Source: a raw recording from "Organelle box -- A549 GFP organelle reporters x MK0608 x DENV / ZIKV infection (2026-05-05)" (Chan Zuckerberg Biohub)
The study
Live A549 human lung adenocarcinoma cells carry one GFP organelle marker and one mCherry virus reporter. Wells combine MK-0608, an inhibitor of viral genome replication, or its solvent DMSO with no infection or dengue or Zika virus.

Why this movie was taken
It is one field of an uninfected well given 30 uM MK-0608, a drug-only control for the collection. Companion movies show uninfected DMSO and Zika-infected DMSO wells. Top left: GFP-SEC61B, marking endoplasmic reticulum. Top right: label-free phase, one plane. Bottom left: mCherry pAL17, a Zika translocation sensor; from general knowledge, such sensors are anchored in the endoplasmic reticulum and move to the nucleus once cut by viral protease. Bottom right: merge, GFP green, mCherry magenta. Spinning-disk confocal, 0.353 µm per pixel. Only four frames, at 0, 6, 12 and 18 h after the first, so events between frames are unseen. GFP is a maximum projection that may not span whole cells. Fluorescence is shown with gamma 0.7 and fixed contrast; bright parts can saturate. Bleaching, drift and focus are uncorrected. Fields of one well may overlap and are not independent replicates.

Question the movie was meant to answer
How do the endoplasmic reticulum marker, the Zika sensor and the cells look over 18 h with the drug and no virus?

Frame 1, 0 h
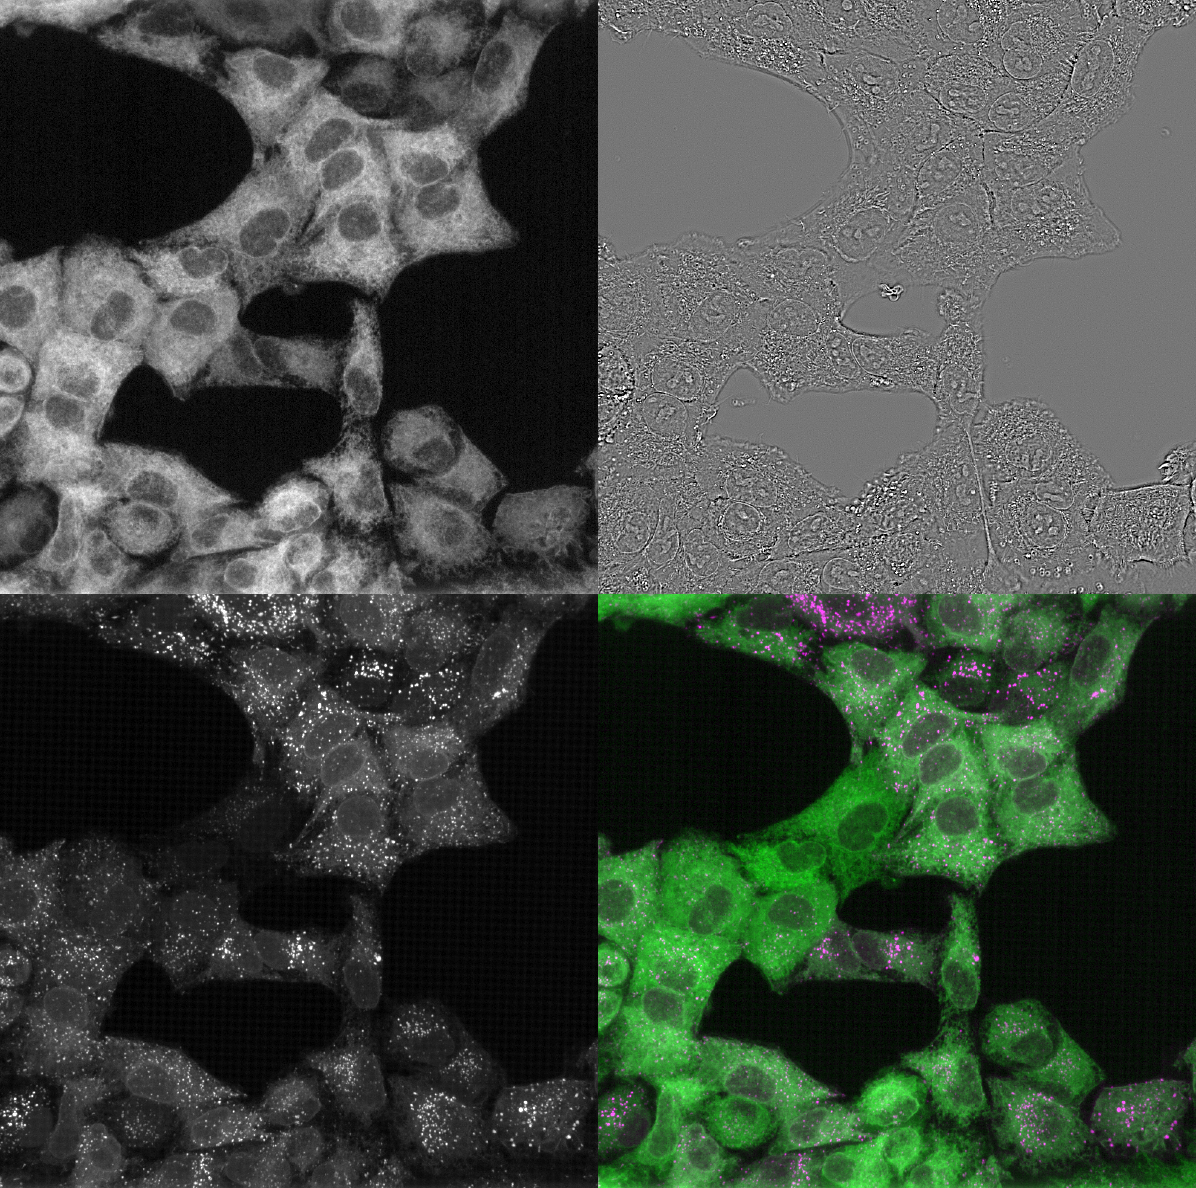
These uninfected A549 cells form an epithelial-like sheet with open gaps, and they keep a continuous endoplasmic reticulum (ER), the membrane system where Zika would translate and replicate its genome. GFP-SEC61B, a translocon subunit, fills the cytoplasm densely around dark nuclei and resolves into a fine network at thin cell margins. The pAL17 sensor should stay tethered to this membrane until viral NS2B-NS3 protease frees its mCherry to enter the nucleus. MK-0608, a nucleoside analogue, blocks the viral RNA polymerase; with no virus present, the well tests whether the drug itself disturbs the ER, the sensor or cell health.

At this first time point the sensor looks largely uncleaved: a faint cytoplasmic haze and nuclear rims fit ER and nuclear-envelope anchoring, and no nucleus outshines its cytoplasm the way a protease-positive one should. Nuclei are not empty, though. Sensor-expressing cells already carry a dim nuclear mCherry haze, about two to five times that in the two nuclei of the sensor-poor patch, so it comes from the sensor and sets the baseline. Many cells also hold bright cytoplasmic mCherry puncta, probably sensor aggregates or acid-resistant mCherry in lysosomes, which this movie cannot distinguish. Expression is uneven: a few SEC61B-rich cells carry almost no sensor, while some sensor-rich cells have weak SEC61B. Most cells are flat and spread, with distinct nucleoli in phase, so they look healthy, though how long they have been in drug is not given.

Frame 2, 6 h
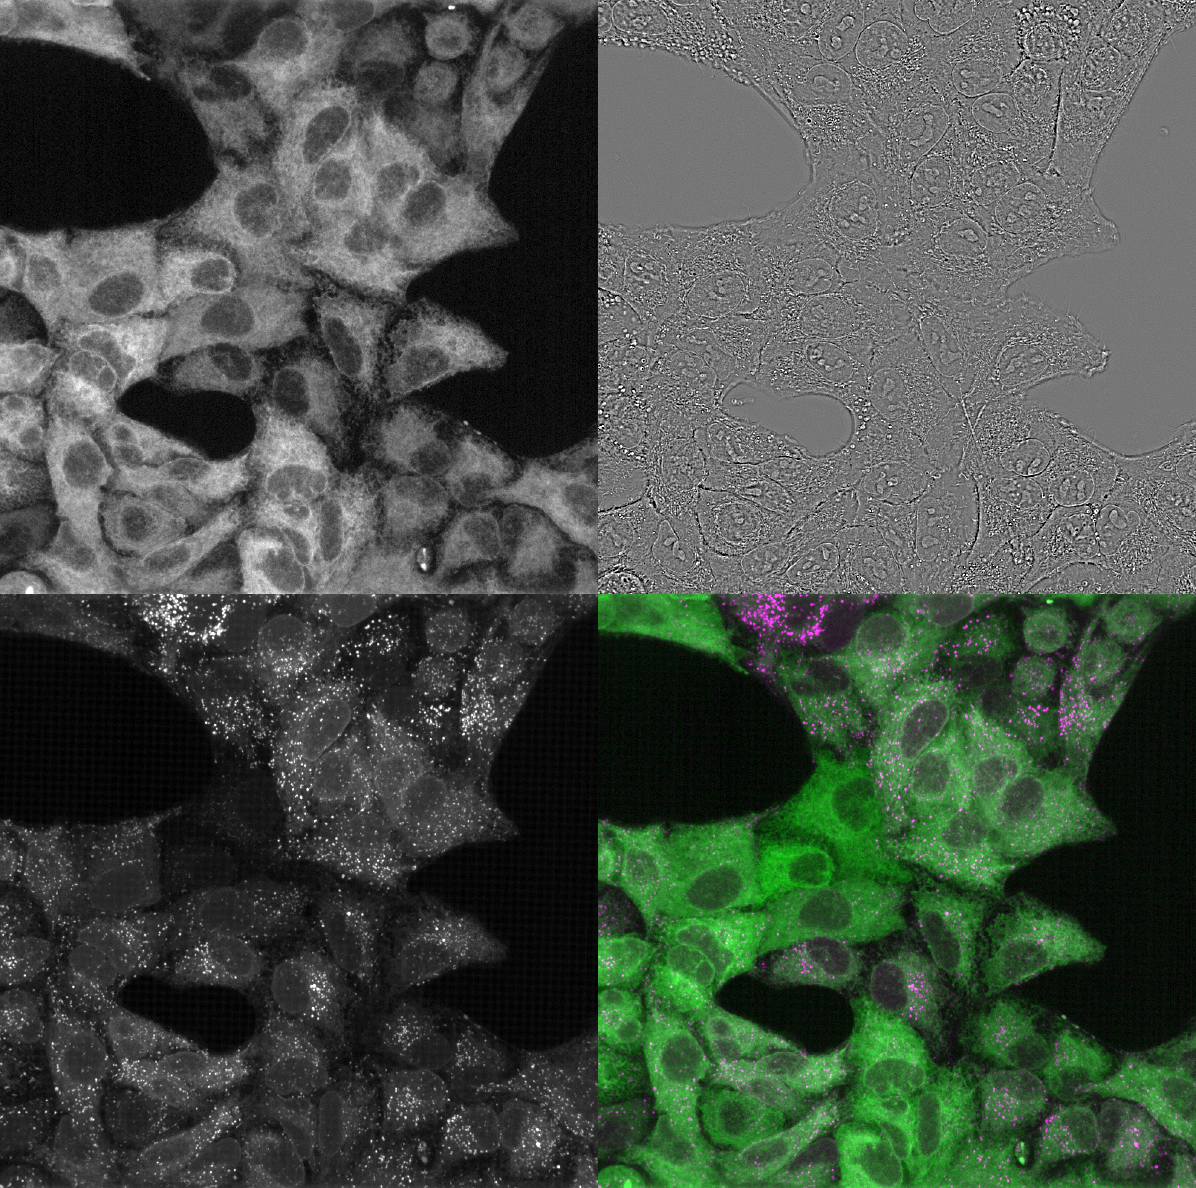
The sheet is closing its gaps, so these drug-treated cells still spread and migrate. The small upper hole has sealed, the hole below it has shrunk to roughly half its length and a third of its area (about 2,100 to 680 µm²), and cells have advanced into the large spaces on both sides. The pointed tip of the central cluster has barely moved, so this is not just stage drift. Lamellipodial crawling into free space probably drives it, perhaps helped by proliferation: two small, rounded neighbours near the upper right could be recent daughters, but no division was captured.

The two sensor-rich, SEC61B-poor cells that bridged the holes appear to have separated, keeping their clustered puncta beside the nucleus. The ER has followed the cells' new shapes, staying dense around nuclei and reticular in thin margins, with no widespread collapse or vacuolation. pAL17 still shows nuclear rims and cytoplasmic puncta. The dim nuclear haze persists in most sensor-expressing cells and is easiest to see in the separated pair, whose nuclei match their cytoplasm in mCherry while SEC61B falls to less than half. It is no stronger than at 0 h and no nucleus is strongly filled, as expected without viral protease.

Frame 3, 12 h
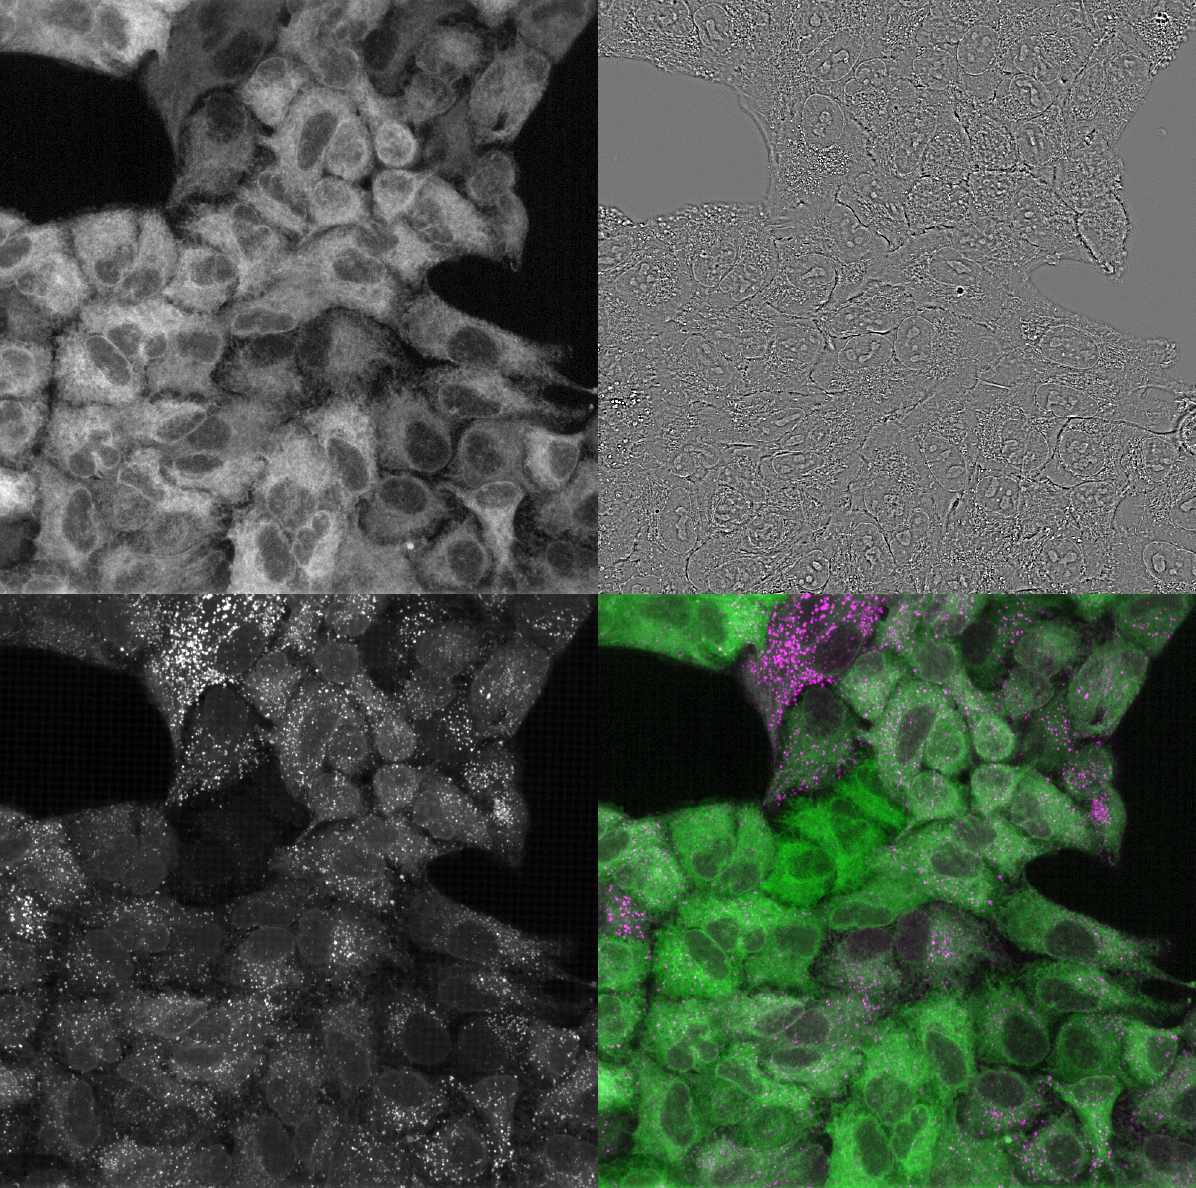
The drug-treated cells keep filling open space, and the sheet is now denser. The lower hole has sealed completely, the left gap has narrowed, and cells have closed in around the right-hand gap. The two sensor-rich, SEC61B-poor cells that flanked the hole now lie side by side where it closed.

Proliferation probably contributes as well as crawling. The sensor-poor patch seems to have gained at least one cell, the large cell to its left now appears as a close pair with a cleft between, and small rounded cells crowd the central cluster. Division was not captured, and migration could account for some of this.

The ER remains dense and reticular, conforming to more compact cells. pAL17 still looks uncleaved: the cell with the brightest puncta, now stretched along the left gap, has a nucleus that looks dark beside them but carries only the same dim haze as its neighbours. Hazy nuclei in the rounded cells are also pale with SEC61B, so overlying ER probably explains those. It does not explain the side-by-side pair, whose nuclei are dark for SEC61B yet as bright as their cytoplasm in mCherry; a low basal pool of free mCherry or out-of-focus signal could. Several nuclei are lobed or multiple. The drug was present throughout, so their early presence does not clear it, but the uninfected DMSO companions show equally lobed and fragmented nuclei, so the trait need not come from the drug.

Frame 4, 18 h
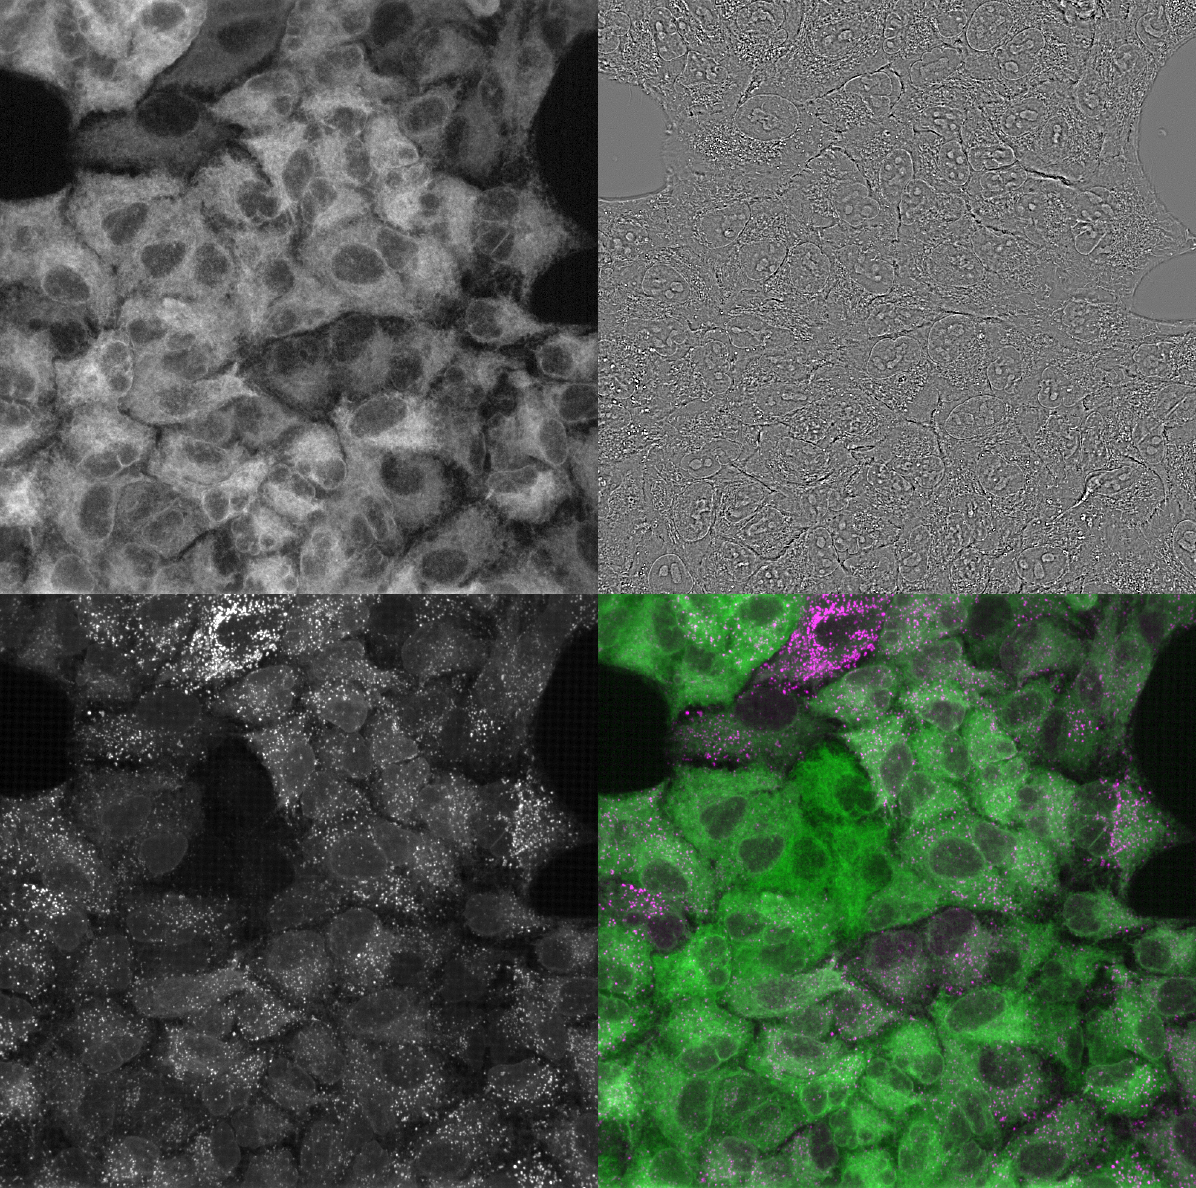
The drug-treated cells have nearly closed the sheet, with cell-free area down from about 14% to 6% of the field. They advanced into the left gap, leaving a small rounded remnant. At the right, the cell with clustered puncta spread to bridge the open space, splitting it into two smooth-edged gaps. The brightest-puncta cell no longer lines the left gap, and its SEC61B-poor neighbour now reaches that edge, so cells exchange places as they crawl. The small rounded cells of the central cluster now look flatter and more tightly fitted, probably respreading, which would fit recent daughters but does not prove division.

The ER stays dense and reticular, without widespread vacuolation or obvious cell death. pAL17 remains mainly in puncta and nuclear rims. Most sensor-expressing nuclei, including the brightest cell's, still carry the dim mCherry haze; it is three to six times that in the sensor-poor nuclei but has not clearly grown since 0 h. A standing pool of free mCherry or out-of-focus signal could account for it, whereas progressive cleavage should make it climb. Over 18 h the drug causes no gross disturbance here, though subtler effects need the DMSO comparison.

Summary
These uninfected A549 cells maintain a continuous ER while crawling, spreading and probably dividing into a nearly closed sheet under 30 µM MK-0608. At 0 h, SEC61B fills the cytoplasm around dark nuclei and forms a network at thin margins, while cells border large gaps and two enclosed holes. By 6 h the upper hole has sealed and the lower has shrunk; by 12 h the lower is gone and cells are more crowded. By 18 h the left gap is a small remnant and a cell has bridged the right-hand space; cell-free area has fallen from about 35% to 6% of the field. Lamellipodial crawling probably drives closure, with proliferation likely contributing, though no division was captured.

The ER reshapes with each cell, remaining dense and reticular. pAL17 stays mainly in nuclear rims, faint cytoplasmic haze and puncta, as expected of a tethered sensor without viral protease. A dim nuclear mCherry haze is present in most sensor-expressing cells from the first frame and does not clearly grow. The drug's target, the viral polymerase, is absent, so this well can reveal only effects on the host cells or the sensor.

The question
The movie answers this partly. It describes the drug-only state clearly: all four frames show reticular ER, spread cells with nucleoli, and no widespread vacuolation or death. Continued gap filling at 6, 12 and 18 h argues against severe toxicity. The sensor shows no progressive nuclear translocation. Its nuclear haze exceeds that of sensor-poor cells but stays at or below cytoplasmic level in flat cells, even in the cell with the brightest puncta; it could be basal free mCherry or out-of-focus signal.

The companions help. Two uninfected DMSO fields show a similar haze and also close their gaps, so neither needs the drug. In a Zika-infected DMSO field many nuclei become mCherry-filled by 12 to 18 h, well above their cytoplasm, so the sensor can respond in infected cells. In a related ER-anchored reporter, nuclear translocation likewise followed dengue infection and not mock treatment (PMC9640912). So few fields cannot exclude slower growth, mild ER stress or a drug effect on puncta.

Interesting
1. A sensor-poor, SEC61B-rich patch persists and seems to gain cells from 0 to 18 h. It could be a clone that lacks or silenced pAL17, and such cells would read as false negatives in infected wells. Persistence is clear; clonality is uncertain. Frequent imaging with lineage tracking, plus sorting and sensor genotyping, would test it.

2. Bright mCherry puncta persist in most cells, and one very bright cell appears to remain so throughout. They could be lysosomal mCherry or ER aggregates, either reducing the cleavable pool. The uninfected DMSO fields hold puncta too, so the drug is not required. Presence is certain, identity unknown. LAMP1 and ER co-labelling and bafilomycin treatment would distinguish these.

3. Several cells have lobed or multiple nuclei, clear from 6 to 18 h, with one two-lobed nucleus already in the sensor-poor patch at 0 h. Equally lobed and fragmented nuclei appear in the uninfected DMSO fields, so the trait need not come from the drug and may reflect failed cytokinesis or aneuploidy in this line; a smaller drug contribution is not excluded. I am fairly sure of the shapes, though projection can overlap neighbours. Nuclear and membrane labels, with counts in DMSO and drug from before dosing, would test it.

